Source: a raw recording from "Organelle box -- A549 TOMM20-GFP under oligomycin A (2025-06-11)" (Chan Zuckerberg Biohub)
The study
Live, uninfected human A549 lung adenocarcinoma cells, endogenously GFP-tagged at TOMM20 (mitochondrial outer membrane), received oligomycin A (0.5 or 5 µM), which blocks mitochondrial ATP synthase, or vehicle DMSO. Imaging began about 3 h or 21 h after treatment; each of the six conditions has 9 fields in one well.

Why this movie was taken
It is one field of well 03 (5 µM oligomycin A, given 21 h before the first frame), part of a systematic collection and not chosen for what it shows; it may be uneventful. Top left: TOMM20-GFP. Top right: brightfield, one plane. Bottom left: nuclear stain. Bottom right: merge, GFP green, nuclear stain magenta. Spinning-disk confocal, 0.349 µm per pixel; only 3 frames, at 21, 22 and 23 h after treatment. Cells can move, divide or detach unseen between frames. GFP is a maximum projection that may not span the full cell depth. Fluorescence is reduced in size, gamma 0.7, at fixed contrast; the brightest parts can saturate. Bleaching, drift and focus are uncorrected. Fields of one well may overlap and are not independent replicates.

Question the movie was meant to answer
What do the mitochondrial marker, nuclei and cell shape look like late after 5 µM oligomycin A, and does anything change across the three frames?

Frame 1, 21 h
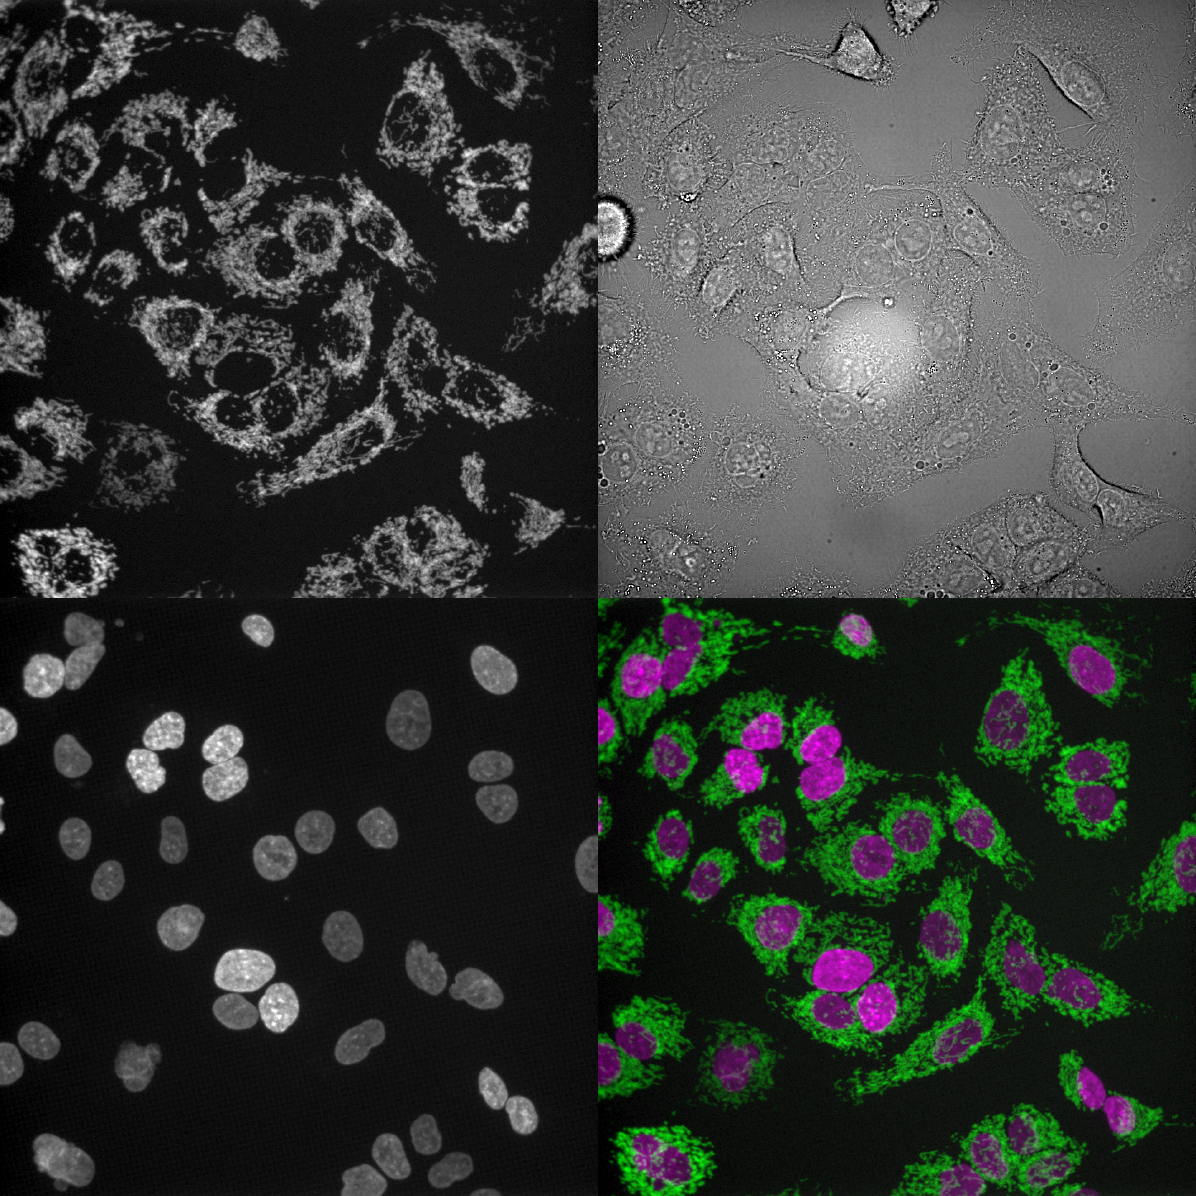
These A549 cells are spread, adherent lung carcinoma cells whose mitochondria are outlined by TOMM20, a receptor of the outer-membrane complex that imports proteins. Normally, respiration pumps protons out across the inner membrane, and ATP synthase lets them back in to make ATP. Oligomycin blocks that return path, so respiration slows and mitochondrial ATP output stops; in other work, blocking ATP synthase pushes cells toward glycolysis (PMC7681096). The test is what 21 h without this ATP source does to mitochondria and cell health. TOMM20 reports outer-membrane shape and abundance, not membrane potential or ATP.

Most cells look alive: they remain flattened, some with long tapering processes, and their nuclei are largely smooth ovals. Their mitochondria form dense perinuclear mats of short rods and threads that thin toward the periphery, so the network has not collapsed into uniform dots. Some cells carry round, dark-rimmed vesicles, probably lipid droplets or vacuoles. A few nuclei are lobed, including one in a cell with weaker TOMM20 signal, and two tiny bodies beside an upper-left nucleus are probably micronuclei. Several nuclei are much brighter, which could reflect DNA content, chromatin compaction or dye uptake. I see no clear mitotic figure, though a rounded cell cut by the left edge holds small, very bright chromatin pieces and could be dividing or dying. A vehicle field at the same time also shows perinuclear rods and threads, lobed nuclei and dark-rimmed vesicles, so none of these features marks oligomycin.

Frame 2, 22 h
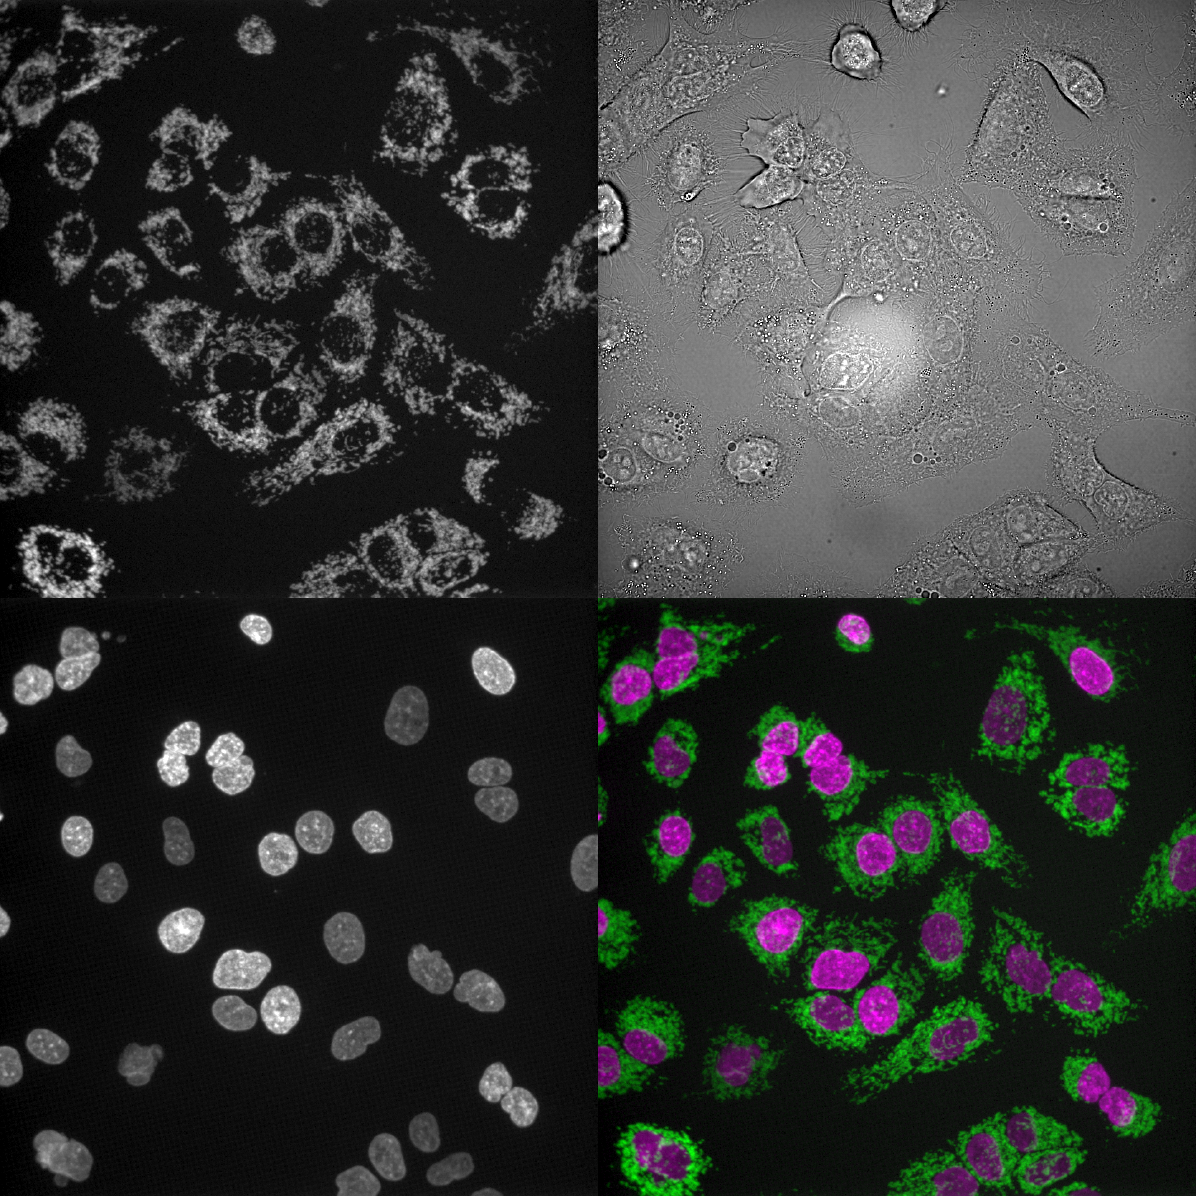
Several cells pull in their margins over this hour. The cell with the long process near the top retracts it and rounds up, leaving fine radial fibres, probably membrane tethers still stuck to the substrate. In the upper-left cluster, four bright-nucleus cells draw in, two of them strongly, and their nuclei move together. The weak-TOMM20 cell with the lobed nucleus also thickens around its nucleus. The response is uneven: many cells stay flat, and the lower-right pair spreads.

In several cells the mitochondria have shifted toward shorter pieces: threads that crossed the nuclei are now mostly dots and short rods, although across the whole field the change is modest. This suggests fission outpacing fusion; in other work, energetic stress does this through AMPK-MFF signalling (PMC11451547) or OMA1 cleavage of OPA1. Vehicle cells shorten their threads over the same hour, so this step need not come from oligomycin. TOMM20 dims mainly in the upper cells, which a neighbouring field also imaged, and little in the lower ones, so extra bleaching is the likely main cause.

About a third of nuclei stain clearly brighter while their typical area hardly changes, favouring dye accumulation over chromatin condensation. One large bright central nucleus, smooth an hour ago, now has a notch. I see no mitosis or apoptotic nuclear breakup. A change this quick so late after dosing could reflect imaging or dye stress.

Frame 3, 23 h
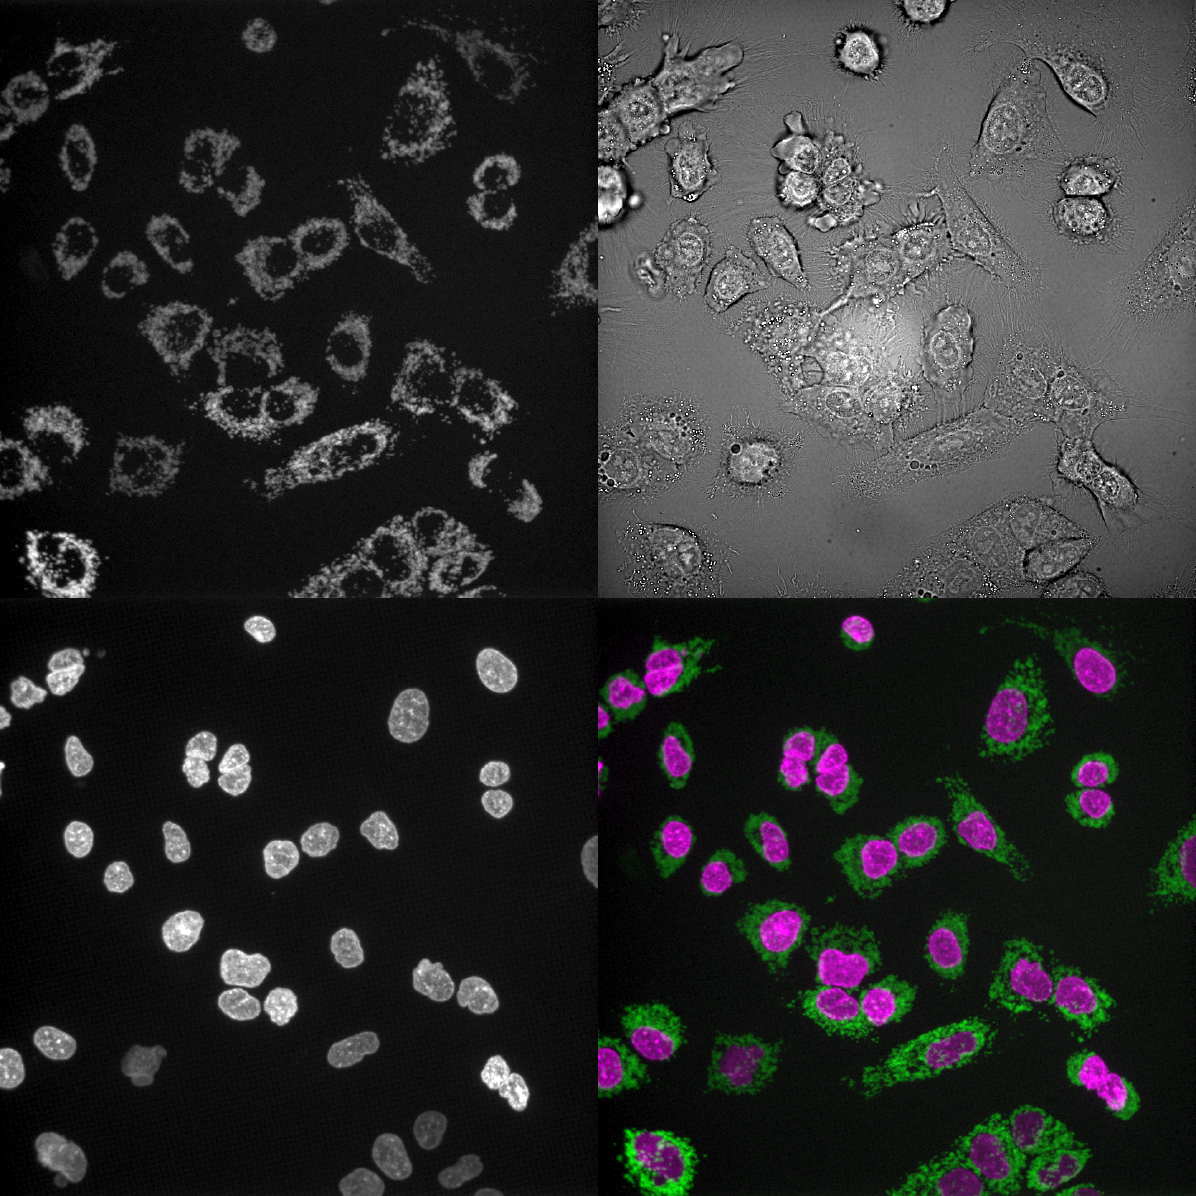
The retraction has spread to much of the field. The paired cells at upper right, spread at 22 h, round up and leave radial fibres. The central oval cell draws in, and the lower-right pair reverses its spreading. The upper-left cluster and corner cells push out blunt lobes, probably blebs, where actomyosin pressure detaches membrane from cortex. Active contraction would need ATP, presumably glycolytic. The elongated lower cell narrows but stays thin, and most of the bottom cluster stays flat. Vehicle fields also change: in one given DMSO 3 h before imaging, many cells round up, leave fibres and bleb by the third frame, and a 21 h DMSO field contracts more mildly. Retraction therefore does not require oligomycin.

Nuclei of contracting cells now shrink in outline, brighten, and sometimes crumple. Across the field the typical nucleus has lost about a fifth of its area since 21 h, while its summed stain has risen by about half. Release from flattening tension probably explains the smaller outline, with nuclei becoming rounder and thicker, but added stain is best explained by further dye entry or retention. None of the nuclei wholly in view breaks apart, so apoptosis is not established.

Mitochondria crowd around the nuclei as cytoplasm withdraws. Threads blur into compact mats there, so further fission is uncertain; flat cells keep distinct rods and dots. TOMM20 has dimmed by roughly 30% per bright mitochondrial area in the upper part of the field, which a neighbouring field also illuminates, but only slightly in the lowest cells. That pattern favours light dose over a uniform loss of protein, although rounded cells may also rise out of the imaged depth.

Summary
Oligomycin blocks ATP synthase, so these A549 cells presumably relied on glycolysis after 21 h of exposure. At 21 h most are flat and attached, with TOMM20-marked mitochondria in dense perinuclear networks of rods and threads. By 22 h some threads have shortened, the cell with the long process has rounded up, and the bright-nucleus cells of the upper-left cluster are contracting. By 23 h retraction reaches much of the field: the upper-right pair rounds up, margins leave radial fibres on the substrate, and some cells bear blunt, bleb-like lobes. Mitochondria crowd inward with the shrinking cytoplasm. The typical nucleus loses about a fifth of its area while its summed stain rises by about half, so loss of spreading tension and added dye probably both act. Most of the bottom cluster stays flat and the lower elongated cell, though narrower, stays thin; the right-edge cell withdraws its margin. TOMM20 dims most in the upper part of the field, which a neighbouring field also imaged, and little at the bottom, as extra bleaching would predict. No mitosis or clear nuclear fragmentation is seen in cells wholly in view.

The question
This movie answers partly. The 21 h frame shows perinuclear mitochondrial networks, mostly smooth nuclei and spread cells, and a vehicle field at the same time looks broadly similar. Change follows: 22 h shows shorter mitochondria in several cells, brighter nuclei and early retraction, and 23 h shows widespread retraction with smaller, brighter nuclei. The shape changes are clear in brightfield. Mitochondrial fragmentation is likely in some cells but modest across the field. Vehicle fields also show brighter nuclei, dimmer TOMM20, shorter threads and contraction during imaging, mildly in one 21 h field and strongly in one 3 h field. The changes therefore do not require oligomycin. Light or dye stress is the leading explanation: cells in the part of the field imaged twice bleach more and mostly retract, while those farthest from it change least. It is not proved, because the lower-right pair contracts outside the shared part. Whether oligomycin adds to the stress cannot be settled from single wells. In other work near-UV light harms cells at low dose (PMC12738901). ATP, membrane potential and death were not measured.

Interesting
1. Early contraction favours some bright-nucleus cells: the top cell and upper-left cluster have bright nuclei at 21 h and contract by 22 h. High dye load could sensitise them to light, or stressed cells could retain more dye. If the stain is Hoechst, cells pump it out through ABCG2 (PMC5381900), so low ATP could raise retention; nuclei at the first frame are indeed brighter in the 5 µM fields than in the vehicle fields viewed. Low confidence, since bright central cells stay spread at 22 h and wells are single. Vary dye and light dose, block ABCG2, and image dye-free cells.

2. One large central nucleus, smooth at 21 h, is already notched at 22 h, before its cell rounds, and the notch persists at 23 h. Neighbouring organelles, cytoskeletal force or lamina weakness could indent it. The deformation is fairly certain, its cause is not. Image lamin, actin and microtubules in three dimensions, with and without blebbistatin.

3. The lower-left cell with a lobed nucleus keeps weak TOMM20 and a dim nucleus while many others brighten, and the bottom-left lobed cell also stays dim but has strong TOMM20. Lobing could reflect earlier abnormal division. Dimness does not mean resistance: the weak-TOMM20 cell thickens by 22 h and draws its margin in by 23 h without gaining stain, so contraction and dye gain can separate. Low confidence: two cells, both in the lower field where light dose was probably lower. Quantify DNA content, dye uptake and survival across many fields, correcting for position.

